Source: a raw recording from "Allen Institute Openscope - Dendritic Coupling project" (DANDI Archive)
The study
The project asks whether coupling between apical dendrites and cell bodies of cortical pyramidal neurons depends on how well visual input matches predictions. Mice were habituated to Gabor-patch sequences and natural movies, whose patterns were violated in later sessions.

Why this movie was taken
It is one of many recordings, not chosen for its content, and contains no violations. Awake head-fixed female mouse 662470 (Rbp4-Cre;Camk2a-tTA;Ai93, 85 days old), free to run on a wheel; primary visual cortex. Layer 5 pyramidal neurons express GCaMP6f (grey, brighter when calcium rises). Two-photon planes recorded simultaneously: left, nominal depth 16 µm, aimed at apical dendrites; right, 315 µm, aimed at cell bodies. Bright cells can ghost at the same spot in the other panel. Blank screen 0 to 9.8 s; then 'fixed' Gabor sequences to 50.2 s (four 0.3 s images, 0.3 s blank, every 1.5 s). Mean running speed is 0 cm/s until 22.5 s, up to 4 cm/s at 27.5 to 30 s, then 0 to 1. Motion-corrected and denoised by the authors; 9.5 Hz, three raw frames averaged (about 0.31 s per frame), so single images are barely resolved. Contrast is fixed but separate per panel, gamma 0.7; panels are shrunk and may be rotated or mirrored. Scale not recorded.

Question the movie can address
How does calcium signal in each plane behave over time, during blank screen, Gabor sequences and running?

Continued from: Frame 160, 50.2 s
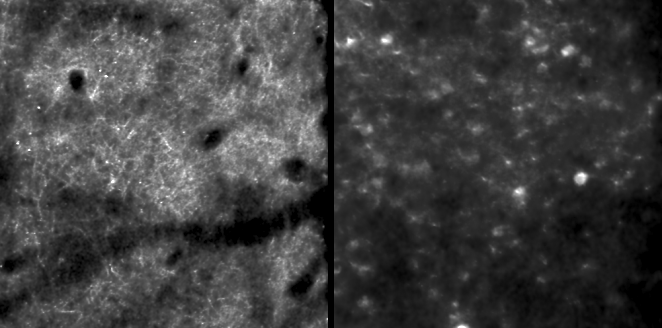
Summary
Layer 5 pyramidal neurons receive input on basal dendrites and on an apical tuft near the surface. Back-propagating spikes or dendritic calcium spikes can link the two ends, and GCaMP6f reports the resulting calcium. During the blank screen, with the mouse still, separated tuft branches lit together at 1.6 s, and deep cells flared out of step (5.0 and 7.3 s). Early Gabor sequences brought little: two neighbouring somata brightened together at 14.2 s, then far more strongly at 20.5 s, before running began. The upper dimmed by 25.2 s and rose again at 27.1 s with the lower. Local tuft events came at 26.8 and 30.0 s, during and at the end of the fastest running. From 31.9 s tuft events were larger and more frequent (around 32.2, 34.4, 37.6, 43.2, 45, 47.3 and 48.9 s), each mostly gone within about a second. Deep structures often rose with them, as at 32.2 and 37.6 s. At 50.2 s the tuft is quiet, but a structure at the deep plane's margin is bright.

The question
Partly answered. The deep plane shows sparse somatic transients in every period, some lasting seconds. The tuft plane shows brief events in sparse branches above a nearly steady felt, rare early and common late. The amount of activity rises and falls in the two planes in the same or the next image more than chance alignment allows (correlation about 0.5 after removing slow drift). Shared input, coupling within neurons and shared tissue movement could each contribute. Neither plane's activity favours a phase of the 1.5 s Gabor cycle, and neither rises as a whole at Gabor onset or during the fastest running; averaging could hide small responses. There was one weak running bout, so its effect cannot be judged. No dendrite can be followed between planes, so coupling within one neuron stays unproven. In sparsely labelled V1 layer 5 neurons, tuft and soma were strongly coupled regardless of visual stimulation or locomotion [PMC6974354].

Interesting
First, one set of tuft branches fired at 34.4 s and again at 37.6 s, and one deep marginal process followed it both times. Repetition makes a single tuft more likely, and the deep process might be its trunk, but two events cannot separate this from shared input. Confidence is moderate. Longer recordings and a traced dendrite would test it.

Second, tuft signals lose half their brightness in about 0.2 to 0.3 s, near the frame time, whereas most somata need 0.4 to 1.2 s. Higher membrane area per volume should speed clearance, and slower somatic kinetics are reported in V1 [PMC6974354], but somata may simply keep spiking. I am confident of the difference, less of its cause. Faster imaging with somatic electrical recording would separate these.

Third, large tuft events cluster after the running bout. A lasting arousal change could do this, but so could chance or the focal shift seen as both planes sharpened between about 19 and 25 s. The event at 1.6 s shows that running is not required, and other recordings of this mouse show wide tuft events before running or with none at all. Confidence in a running effect is low; many bouts with pupil tracking would test it.

Fourth, a few somata stay bright and look filled, whereas some dim ones are ring-like. Strong expression with GCaMP in the nucleus could explain this; persistent high calcium or blur could too. A nuclear marker and calcium-independent excitation would test it.

